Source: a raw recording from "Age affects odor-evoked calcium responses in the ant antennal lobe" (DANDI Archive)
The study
The authors image odour-evoked calcium signals in the antennal lobe of living clonal raider ants (Ooceraea biroi), about two weeks old (nurse-like) or two months old (forager-like), to ask whether odour coding differs with age. Ants received five general odorants, two alarm pheromones or paraffin oil solvent; odours were at 3% or 48%.

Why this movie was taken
It is one of many trials, not selected for what it shows. A 60-day-old worker received 48% (v/v in paraffin oil) 4-methyl-3-heptanol, an alarm pheromone, triggered from 2.4 to 7.4 s. GCaMP6s, expressed in Orco-positive olfactory sensory neurons, reports calcium in their axons in the glomeruli. Two-photon imaging of the right antennal lobe; up is lateral, right is anterior, though the picture may be rotated or mirrored. Top row: mean of 4 planes 25-70 µm deep; bottom: 4 planes 85-130 µm deep; other glomeruli are missed. Left: fluorescence. Right: dF/F against the first 3 volumes (dark grey none, brighter a rise, black a fall). 40 volumes, 1.21 s apart, 0-47.18 s; 0.385 µm per pixel. Planes are aligned in x and y only: depth shifts can cause flicker or mottling, and bleaching slow dimming.

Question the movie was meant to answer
Does calcium in the antennal lobe change around the odour presentation, and if so where, when and for how long?

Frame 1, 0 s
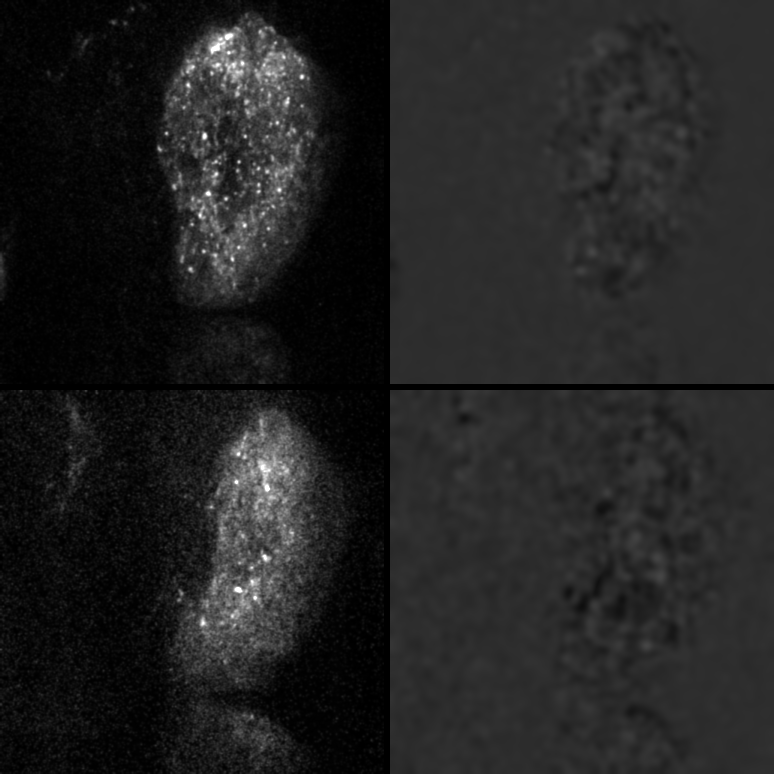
The antennal lobe is resting before the odour arrives. Olfactory sensory neurons in the antenna carry receptors built from one tuning subunit plus the co-receptor Orco; an odorant that fits depolarises them, spikes travel down the antennal nerve, and calcium enters their axon terminals to drive transmitter release. In other work, neurons sharing a receptor converge on the same glomerulus, and clonal raider ants have about 500 glomeruli, so the set of glomeruli that light up is the odour's code. GCaMP6s here reports only this sensory input, not the local interneurons or projection neurons that process it. The experiment asks which axons in an old, forager-like worker answer a strong dose of the alarm pheromone 4-methyl-3-heptanol.

GCaMP-bearing axons fill the oval lobe at both depths, and the dim tissue across the gap on the medial side is probably the other antennal lobe. The baseline glow shows where the reporter sits as well as resting calcium; the scattered bright points are probably reporter clumps or autofluorescent granules. The dF/F shows only faint mottling of rises and falls, as expected in a baseline volume, with no glomerulus clearly active. Delivery starts at 2.4 s.

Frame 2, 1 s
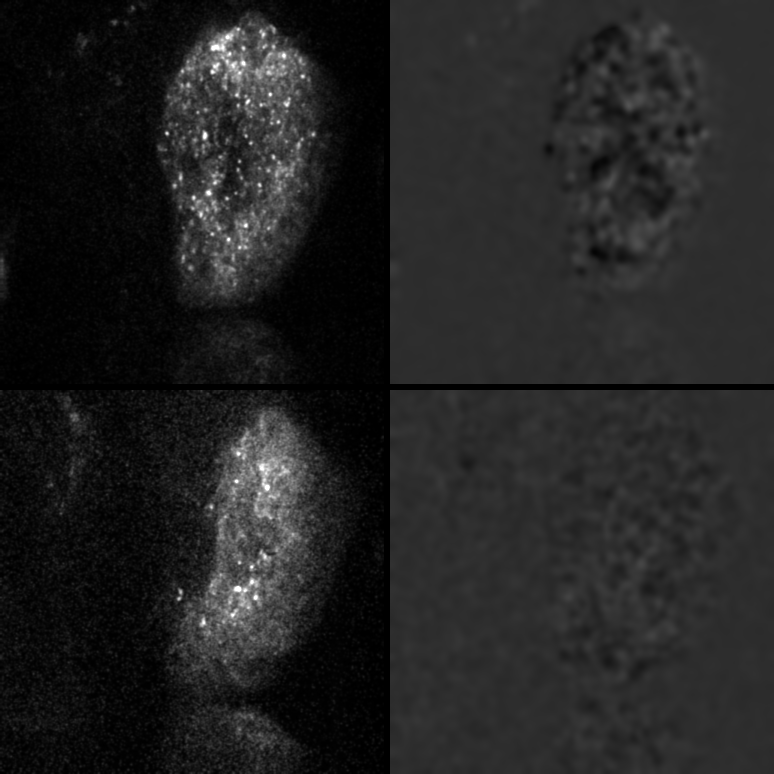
The antennal lobe is still at rest, as it should be with the odour more than a second away, and no glomerulus has switched on. In the superficial planes GCaMP6s dF/F is more mottled than before, with rises and falls about equally common and side by side in small patches across the whole lobe, while the deeper planes have become quieter. Sensory axons responding to an odorant would instead brighten together, filling glomerulus-sized territories. A small shift of the tissue in depth, perhaps from the living ant moving, explains this better than a loss of calcium, because it would swap bright granules and dim neuropil in and out of the imaged planes.

Spontaneous firing of the sensory neurons may contribute, but it cannot be separated from that movement here. The mottling therefore sets the flicker level that a true response to 4-methyl-3-heptanol must exceed, particularly in the superficial glomeruli.

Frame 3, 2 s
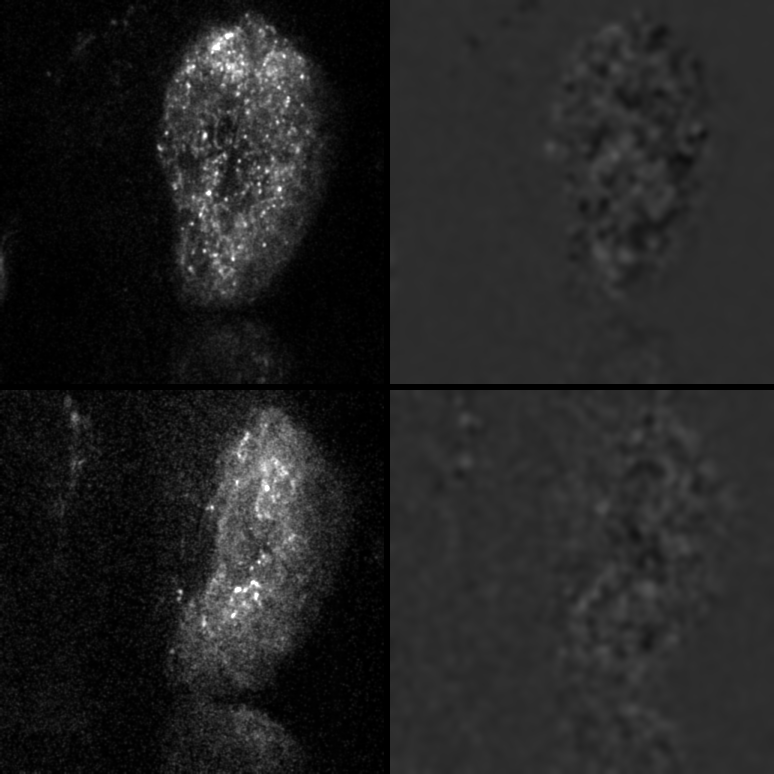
The sensory axons have not visibly responded, although this volume begins just as the odour valve is triggered. The vapour still has to reach the antenna, enter the pores of the sensilla and bind Orco-containing receptors; spikes must then reach the lobe, and GCaMP6s itself takes some hundreds of milliseconds to brighten, so silence here says nothing about whether the ant detects 4-methyl-3-heptanol.

In the superficial glomeruli, the dark patches seen a second ago have eased, and several have given way to weak rises, for instance in the middle and medial parts of the lobe. The deeper planes are slightly more mottled, again with rises and falls intermixed. Such quick reversal fits small depth shifts better than calcium building up in particular axons. Because this volume is also one of the three that define the baseline, its rises and falls must partly offset those in the other two.

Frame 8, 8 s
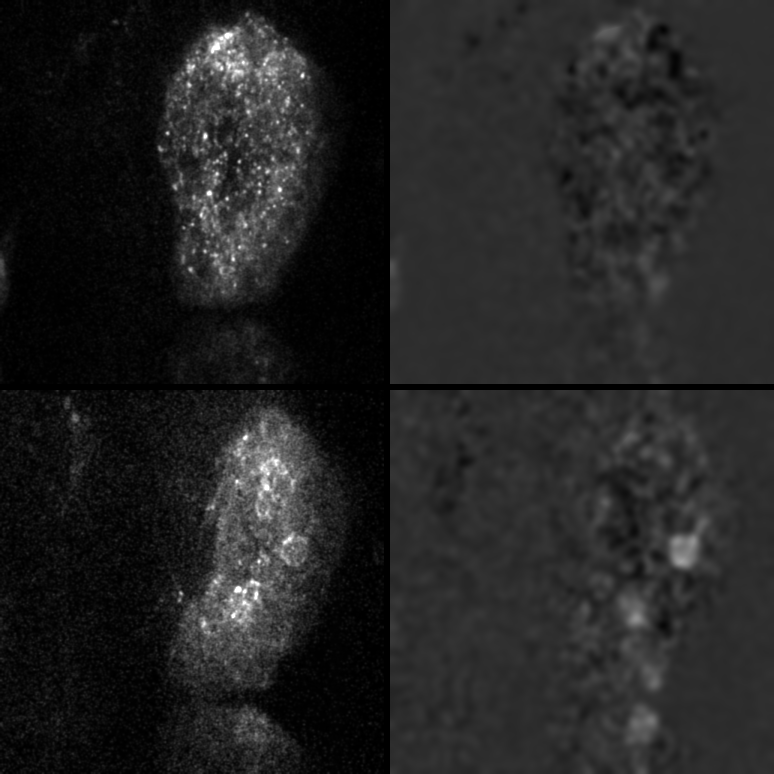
A small set of glomeruli has now answered 4-methyl-3-heptanol. Nothing is clear until about 5 s. At 6 s the sensory axons of a glomerulus near the anterior edge brighten together with a dim territory at the medial end, both deep in the lobe. The medial axons are the quicker: they are near their full rise by 8 s, when the anterior glomerulus is only part-way up. A blurry mid-lobe territory follows at 7 s, and a compact core appears beside it at 8 s. Unlike the flicker, these rises stay in place and grow, so calcium is probably building up in the terminals. Different receptor affinities could stagger the rises. The lag of over 3 s after the trigger is too long for transduction alone and probably includes vapour travel.

The anterior glomerulus now shows a bright rim in raw fluorescence, perhaps because terminals concentrate in its outer shell; the thin streak leaving it may be its incoming axons. A patch across the medial gap rises as early as the medial territory, perhaps the other lobe receiving input from its own antenna. The superficial glomeruli mostly flicker, but a faint rise at their medial end has joined by 8 s. The response is sparse and has not fallen a second after the valve closed.

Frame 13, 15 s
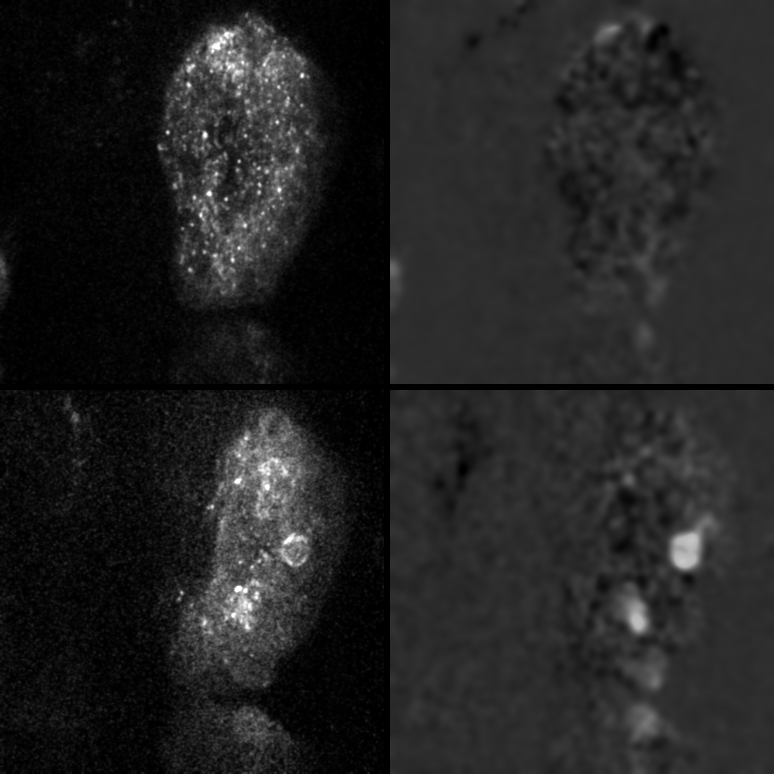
The responding sensory axons keep gaining calcium after the odour valve closes. The anterior glomerulus brightens until about 12 s, then stays near that level at 15 s, over 7 s after closure. The mid-lobe response sharpens into a compact bright core with a dimmer lateral flank, and also holds. GCaMP6s usually decays within a few seconds, so slow reporter decay alone cannot explain a continuing rise. The neurons probably keep firing, perhaps because 4-methyl-3-heptanol from this strong dose lingers in the tubing or on the antenna, or leaves its receptors slowly; in moths, odour sticking to delivery tubing prolongs receptor neuron responses, and a sustained discharge can remain even with little tubing (PMC11449909).

The signal stays confined to a few territories. The anterior glomerulus's raw rim is brighter, and its streak persists, curving away laterally and anteriorly, which supports the incoming-axon reading. A thin dim seam crosses it, perhaps separating terminal clusters or two abutting glomeruli. The medial response looks weak because its axons are dim at rest, yet their proportional rise, 80-90%, matches the anterior glomerulus. Faint rises persist above it and across the gap in the superficial planes, so these territories may span both depths. The probable other lobe stays active.

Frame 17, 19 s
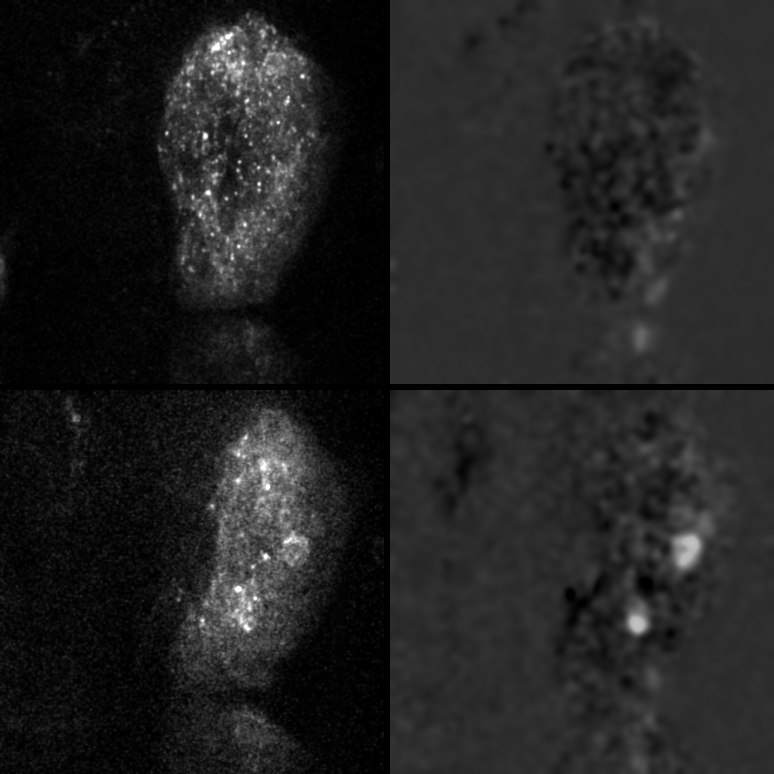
The two strongest sensory inputs are still active almost 12 s after the valve closed, while the dimmer ones have begun to fade. The anterior glomerulus stays within about a tenth of its plateau through 18 s, and the mid-lobe core remains bright as its lateral flank dims. The medial response falls from 15 s to about two-thirds of its peak at 18 s, and the probable other lobe falls with it, so calcium there may be clearing as 4-methyl-3-heptanol drops below what those neurons need to keep firing.

Movement makes that reading less certain at 19 s. Within one volume, the anterior glomerulus becomes notched, its raw ring changes into a fuller patch, its axon streak blurs and new falls appear at both depths. Meanwhile, the patch in the probable other lobe dims in the deep planes but brightens in the superficial ones. Tissue shifting in depth, bringing deeper structures into the upper planes, explains this better than sudden calcium clearance. The superficial medial rise jumps in the same volume, but it has been there since about 8 s, so movement explains the jump and not the rise itself.

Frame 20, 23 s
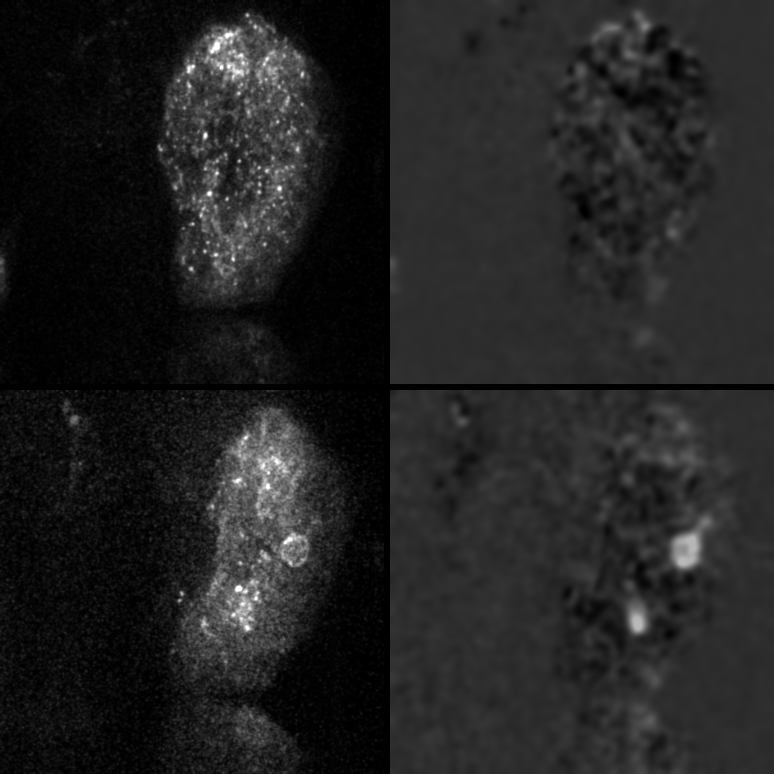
The two strongest sensory inputs remain active almost 16 s after the valve closed, so their neurons are probably still being driven by lingering 4-methyl-3-heptanol. The anterior glomerulus recovers its rounded outline by 21 s but has slipped about 15% below its plateau by 23 s, perhaps the first sign of calcium clearing there. The mid-lobe core has not declined.

The notch at 19 s was not calcium clearing from part of the glomerulus: shape, raw ring and axon streak all return, as expected if the tissue moved back in depth. The raw rim fits sensory terminals concentrated in an outer shell, as described in honeybee glomeruli, where the core receives less antennal input. At 23 s dF/F is only slightly higher around the rim than in the centre, so calcium has risen by a similar proportion in both.

The mid-lobe flank and medial response reappear at 21 s, so part of their loss at 19 s was displacement. The medial response is still below its 15 s level and sinks to about half its peak by 23 s, so calcium is probably clearing there too. The superficial medial rise drops back to its earlier level as the deep ones return, consistent with displacement, while the new lateral mottling at both depths looks like further movement, not recruitment.

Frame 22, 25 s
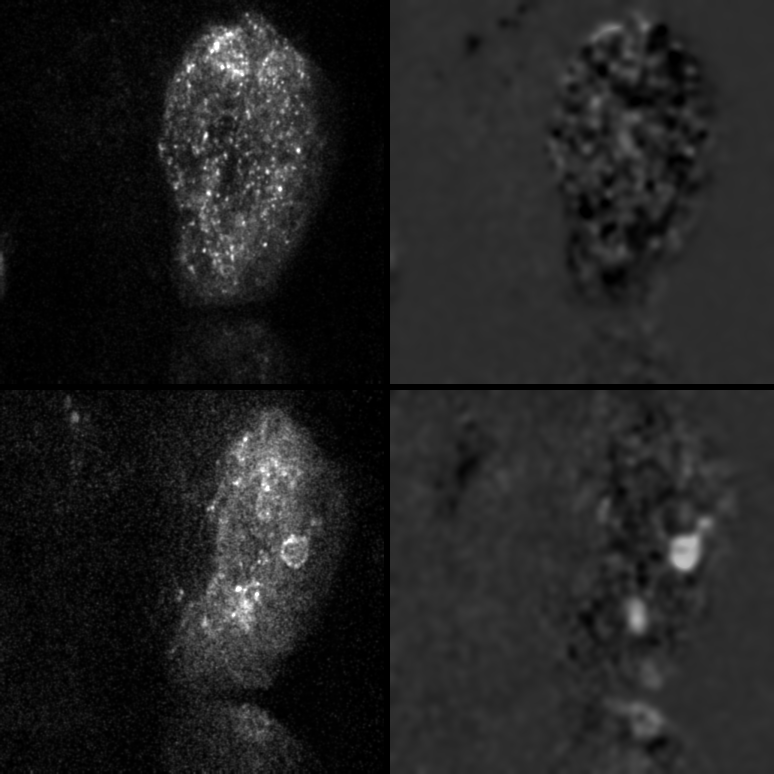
The sensory response to 4-methyl-3-heptanol persists 18 s after the valve closed, with the anterior glomerulus at about four-fifths of its plateau and its incoming axons still active. In the mid-lobe territory, the bright core dims by about a third and evens out with its lateral flank. Calcium may be starting to clear there, but the tissue is again shifting in depth: superficial falls deepen, especially medially, and the medial response becomes more compact within the same volumes. The lateral rises in the deep planes have mostly gone, supporting movement over recruitment.

Across the medial gap, the diffuse rise resolves by 25 s into a rounded, glomerulus-sized rim with a dimmer middle. This strengthens the idea that a discrete glomerulus in the other lobe also responds, perhaps a counterpart of one seen here. In the anterior glomerulus, a dim seam crosses the upper half of the dF/F signal, so dF/F alone does not show a simple shell, although the raw rim remains.

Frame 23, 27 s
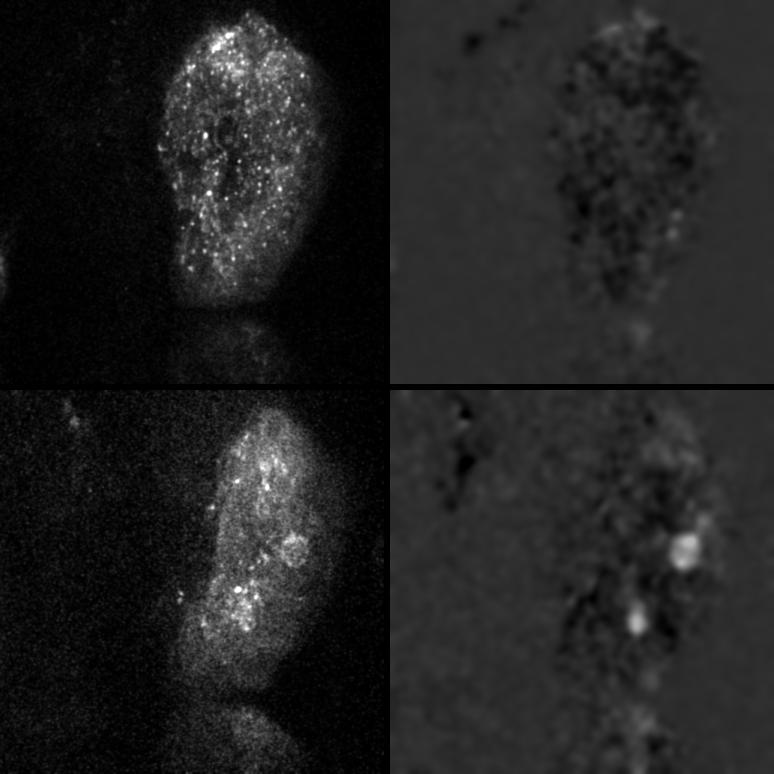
The two main sensory inputs still carry raised calcium more than 19 s after the valve closed, but they have begun to recover. The tissue has shifted in depth again to a view much like that at 19 s: the anterior glomerulus's raw ring fills in, its axon streak fades, and its brightest terminals lie along the lateral edge. Compared with that matching view, the anterior glomerulus and the mid-lobe core are each about a quarter dimmer. Displacement alone should not produce that, so calcium is probably clearing slowly as the drive from 4-methyl-3-heptanol weakens.

As at 19 s, the probable other lobe loses its rim-like deep response while a faint rise appears above it in the superficial planes. The mid-lobe core is compact again while its lateral flank dims, so its change of shape at 25 s was probably displacement, though only part of its brightness returns. The medial response is fainter, at under half its peak. Broad, faint rises at the lateral end of the deep planes probably reflect movement, since they lack a glomerular outline.

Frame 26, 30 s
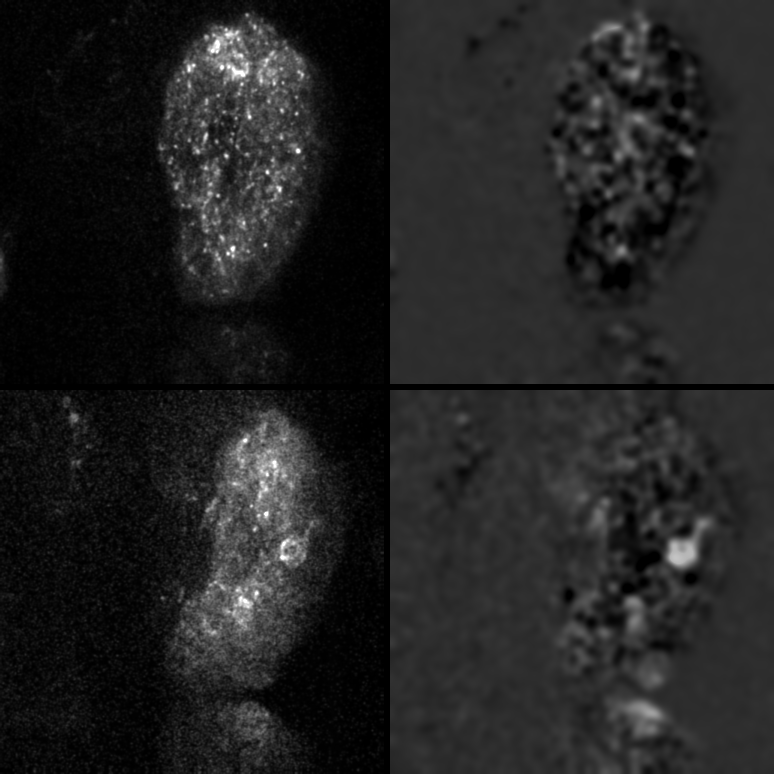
The strongest sensory input is still active almost 23 s after the valve closed. The anterior glomerulus holds at about two-thirds of its plateau through 29 s, and the mid-lobe core stays steady from 27 to 29 s. Then, within one volume, the anterior raw ring sharpens around a dark centre, its dF/F brightens over a smaller area, and its axon streak becomes crisp where it joins the lateral-anterior edge, strengthening both the shell and incoming-axon readings.

Calcium cannot have shifted that abruptly everywhere: falls and rises break out across both depths, so the tissue has moved in depth again, probably because the living ant moved. The lobe resembles its state at 25 s, with the mid-lobe core replaced by a dimmer, elongated signal and the medial response rounder and larger. The probable other lobe brightens strongly too. The bright anterior slice at 30 s is being compared with a baseline taken at another depth, so it does not show that the slow decline of the previous seconds has reversed.

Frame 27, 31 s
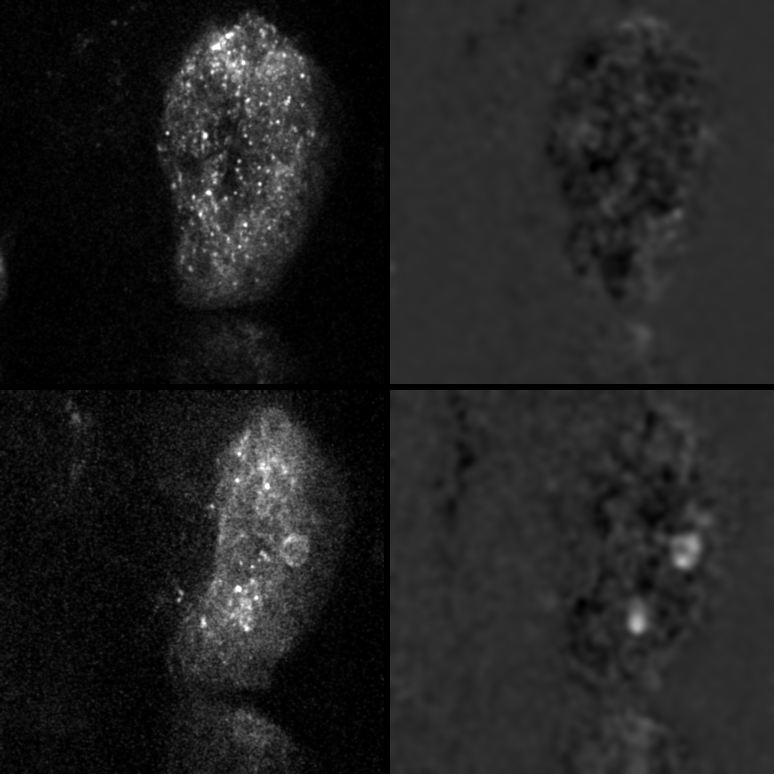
The mid-lobe sensory axons still hold raised calcium about 24 s after the valve closed: their compact bright core is back within one volume of looking dim and elongated. GCaMP6s could brighten that fast with renewed firing, but the anterior glomerulus dims, the medial response almost vanishes and the probable other lobe fades in the deep planes in the same step, while a faint rise appears above it. The tissue has probably moved back in depth, and the strong mottling of the superficial glomeruli subsides with it. The core is as bright as at 27-29 s, though still about a quarter below its level at 19-22 s, so it has not cleared further in the last few seconds.

The anterior glomerulus, in a view matching 29 s, has fallen by about a quarter since then, to half its plateau, so its input is probably weakening. It is now a patchy dF/F ring with a dim centre, brightest along its medial side, and its axon streak is faint and nearly detached. This again fits terminals concentrated in an outer shell, though a slice through a different depth could look similar.

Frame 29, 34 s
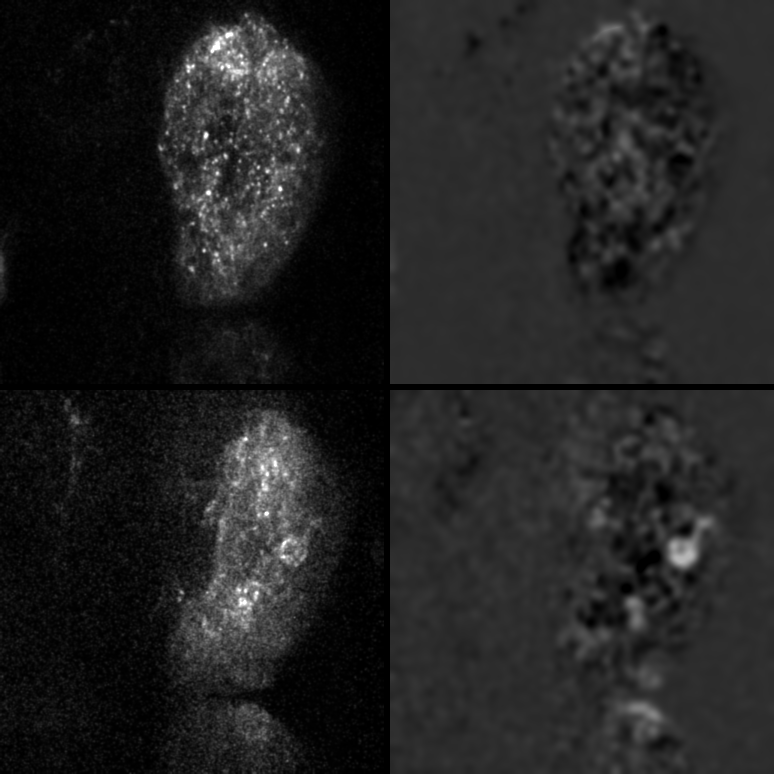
The anterior glomerulus's sensory axons still carry raised calcium almost 27 s after the valve closed. At 33 s the glomerulus fills in at a little over half its plateau; by 34 s it is a bright ring around a small dim centre, rejoined to its axon streak, with a matching dark-centred ring in raw fluorescence. This view resembles the one at 30 s, and the same slice is now about a tenth dimmer, so its input is declining only slowly. The shell-like arrangement recurs.

The mid-lobe core stretches and dims by about a quarter at 33 s, before the mottling returns, then becomes two faint, joined patches. Calcium clearance probably contributes to the first step. In the second, the medial response and the rim-like signal in the probable other lobe strengthen together while mottling breaks out at both depths. The lobe is probably shifting back and forth in depth, perhaps driven by muscle or body-fluid movements. The new faint lateral and posterior rises are therefore poor evidence of recruited glomeruli.

